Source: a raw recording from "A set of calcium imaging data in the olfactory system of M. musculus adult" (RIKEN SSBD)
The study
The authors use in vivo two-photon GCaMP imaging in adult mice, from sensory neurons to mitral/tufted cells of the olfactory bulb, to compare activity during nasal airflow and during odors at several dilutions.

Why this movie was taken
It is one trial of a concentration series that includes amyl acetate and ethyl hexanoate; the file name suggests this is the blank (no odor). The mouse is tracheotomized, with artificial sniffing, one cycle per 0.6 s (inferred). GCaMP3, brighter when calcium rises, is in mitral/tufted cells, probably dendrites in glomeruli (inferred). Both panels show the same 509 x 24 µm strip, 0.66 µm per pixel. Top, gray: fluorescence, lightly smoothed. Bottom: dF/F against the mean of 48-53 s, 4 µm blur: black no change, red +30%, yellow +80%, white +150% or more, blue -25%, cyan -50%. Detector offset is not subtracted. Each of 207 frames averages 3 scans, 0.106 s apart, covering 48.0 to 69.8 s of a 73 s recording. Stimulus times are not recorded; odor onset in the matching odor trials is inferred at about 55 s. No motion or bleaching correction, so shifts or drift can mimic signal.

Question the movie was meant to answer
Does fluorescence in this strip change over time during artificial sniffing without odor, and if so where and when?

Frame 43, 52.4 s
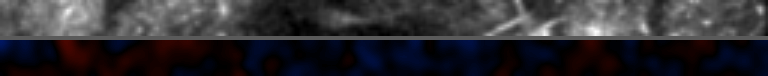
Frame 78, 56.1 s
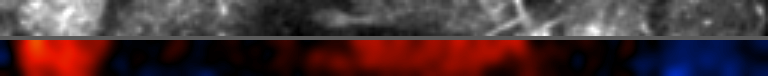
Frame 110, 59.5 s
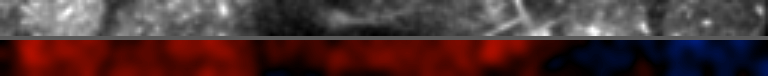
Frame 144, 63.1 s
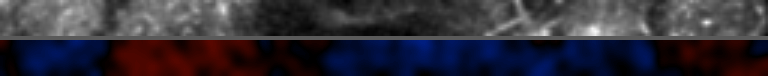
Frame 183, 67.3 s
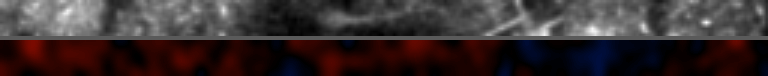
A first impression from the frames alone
Two separate territories respond strongly and transiently in a supposed no-odor trial. Seen: after about 7 s of only sniff-rate fluctuation, both territories brighten together within about one frame at 55.2 s. The patch reaches about 50% on average near 55.8 s and the dim zone about 30%. Both fade and fall through baseline near 61.5 s, while the neuropil between them stays near baseline at first. The sharp borders fit glomeruli, and movement would not light two distant patches and spare the tissue between. The timing matches the inferred odor window, and the strongest amyl acetate and ethyl hexanoate glomeruli stay near baseline (earlier notes). Inference: the blank stimulus is itself a sensory input, through a flow or pressure step at valve switching, a humidity change, or a trace odor or solvent in the line. It would contaminate 'blank' subtraction and low-dilution odor maps in exactly these glomeruli.

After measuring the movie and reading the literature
Two smell-map patches respond in one "no-odor" trial
In the one mouse trial labelled (by inference) as no-odor, two patches of the brain's first smell center switched on at about the time odors start in other trials and dropped after about as long as an odor lasts, but these movies cannot say whether the cause was a trace smell, a change in the air stream or a mislabelled odor.

What caused this response cannot be tested here: there is one blank trial, no second blank, and no clean-air, solvent or flow record. What is seen is clear. In that trial the end patch and the dim zone beside the branching dendrites brighten at 55.19 s, by about 51% and 62% over two seconds. At first the tissue between changes by 3% and the ethyl hexanoate glomerulus by 2%. Neither territory shows an event above 6% in any of five pre-stimulus baselines. Image shift is 0.1 µm or less. Averaging of scans and blurring limit timing to about 0.1 s but cannot produce a six-second rise in two separate places.

The response is tied to the stimulus window. In five of five trials the first clear response starts on the rising side of a sniff, and one delivery time near 55.1 s fits all. The blank response lasts 6.35 s from onset to steepest fall, against 6.45 s in the ethyl hexanoate glomerulus in three of three trials. Amyl acetate does not match: its driven neuropil stays high longer. The two territories also start later in some odor trials.

A chemical trace is my narrow lead. Only two territories respond, and their sniff phase advances 24-32 ms, outside the baseline range; odors, not airflow rate, are said to shift phase. But regions that do not respond change too: sniff amplitude in the intervening neuropil rises 13-22% and its phase advances slightly, while the far end loses about 30%. A change in flow or humidity is therefore not excluded. The trace is unlikely to be ethyl hexanoate, whose glomerulus responds fully at 1:8100 and is flat here. A dilute amyl acetate trial remains possible because the blank label is inferred.

The more interesting rival is a valve-linked, non-chemical input hidden by odor-driven inhibition. The end patch rises early in four of four odor trials, most at the weakest ethyl hexanoate dose (35% against 13 and 15%). The dim zone gives no such ordering (19, 8 and 18% from weak to strong), and patterns inside the territories differ between blank and odor trials. With one trial per dose, dose and trial order cannot be separated.

The first reader was right that this trial contains a sensory stimulus. That it contaminates odor maps is untested. The nearest paper opened describes glomerulus-specific, airflow-dependent activity, and inhibition at high concentration is known. What is left is one trial's window-locked response in two territories, worth checking against the lab's own valve and file logs. The likely source paper could not be read.

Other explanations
1. Flow, pressure or humidity step at the valve (about 0.32).
   - For: P1 rises in 4 of 4 odor trials and most at the weakest ethyl hexanoate dose (+35% against +13 and +15%; 3 doses, one trial each); neuropil sniff amplitude rises 13-22% in the blank; airflow-sensitive glomeruli are known.
   - Against: the neuropil between does not rise at onset; sniff period is unchanged; the blank pattern differs from the odor-trial pattern inside both territories (r = 0.39-0.58 over 10-170 px).
2. Mislabelled or very dilute odor trial, for example amyl acetate (about 0.25).
   - For: 'blank' is inferred from a file name; P1 responds to Aa300 (+21%).
   - Against: the right part of D2 is -1% early in Aa300 and +67% here, and Aa300's fast edge glomerulus is nearly flat here. Concentration-dependent inhibition could explain both.
3. Spontaneous event (about 0.03). None in five 7 s baselines; onset and duration match the stimulus.
4. Motion, focus, bleaching, display or averaging (about 0.02). Three-scan averaging and the 4 µm blur limit onset to about 0.1 s and soften borders, but cannot create a 6 s rise in two separate places; the rise is also in the gray panel, outside the color scaling.

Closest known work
- PMC13116878 (opened, passages read), nearest: basal glomerular activity depends partly on airflow, and it cites Iwata 2017 for airflow-responsive mitral cells with dendrites in 80% of glomeruli. Same: glomerulus-specific non-odor drive. Left as new: a window-locked response in a single trial labelled blank, in two territories.
- PMC12506969 (opened, passages read): mice discriminate airflow through the nose; states that airflow rate raises amplitude without shifting phase. Differs: interneurons, deliberate flow.
- PMC11908152 (opened, passages read): nearly half of mitral/tufted glomeruli rise then fall with odor concentration through inhibition. Relevant to the dose trend; no blank response in the passages read.
- PMC9352350 (opened, passages read): sensory-input maps with blank and solvent controls, and washing against inter-trial contamination.
- PMC3610170 (opened, passages read): sniff bursts in clean air raise mitral/tufted fluorescence, diffusely.
- PMC3027679 (not opened): nasal flow rate reshapes rat bulb odor responses.
- PMC6596515, PMC2227320 (tried, not in the open collection).

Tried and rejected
- Spontaneous event: none in 5 of 5 baselines.
- Motion or focus: registration shift 0.1 µm or less.
- Ethyl hexanoate carry-over: its glomerulus is flat.
- Baseline sniff modulation as predictor: weak, r = 0.35.
- 'No flow change because the neuropil is unaltered' (my earlier argument): withdrawn. Against the null from five baselines, neuropil amplitude and phase do change.
- 'Onset within one sniff in every territory': narrowed. P1 and D2 lag in some odor trials.
- Dose-ordered reduction in D2 across the ethyl hexanoate series: not seen (+18, +8, +19% from strong to weak).
- Guessed second blank, file 12: unavailable. Color decoding: one failed, one unreliable.

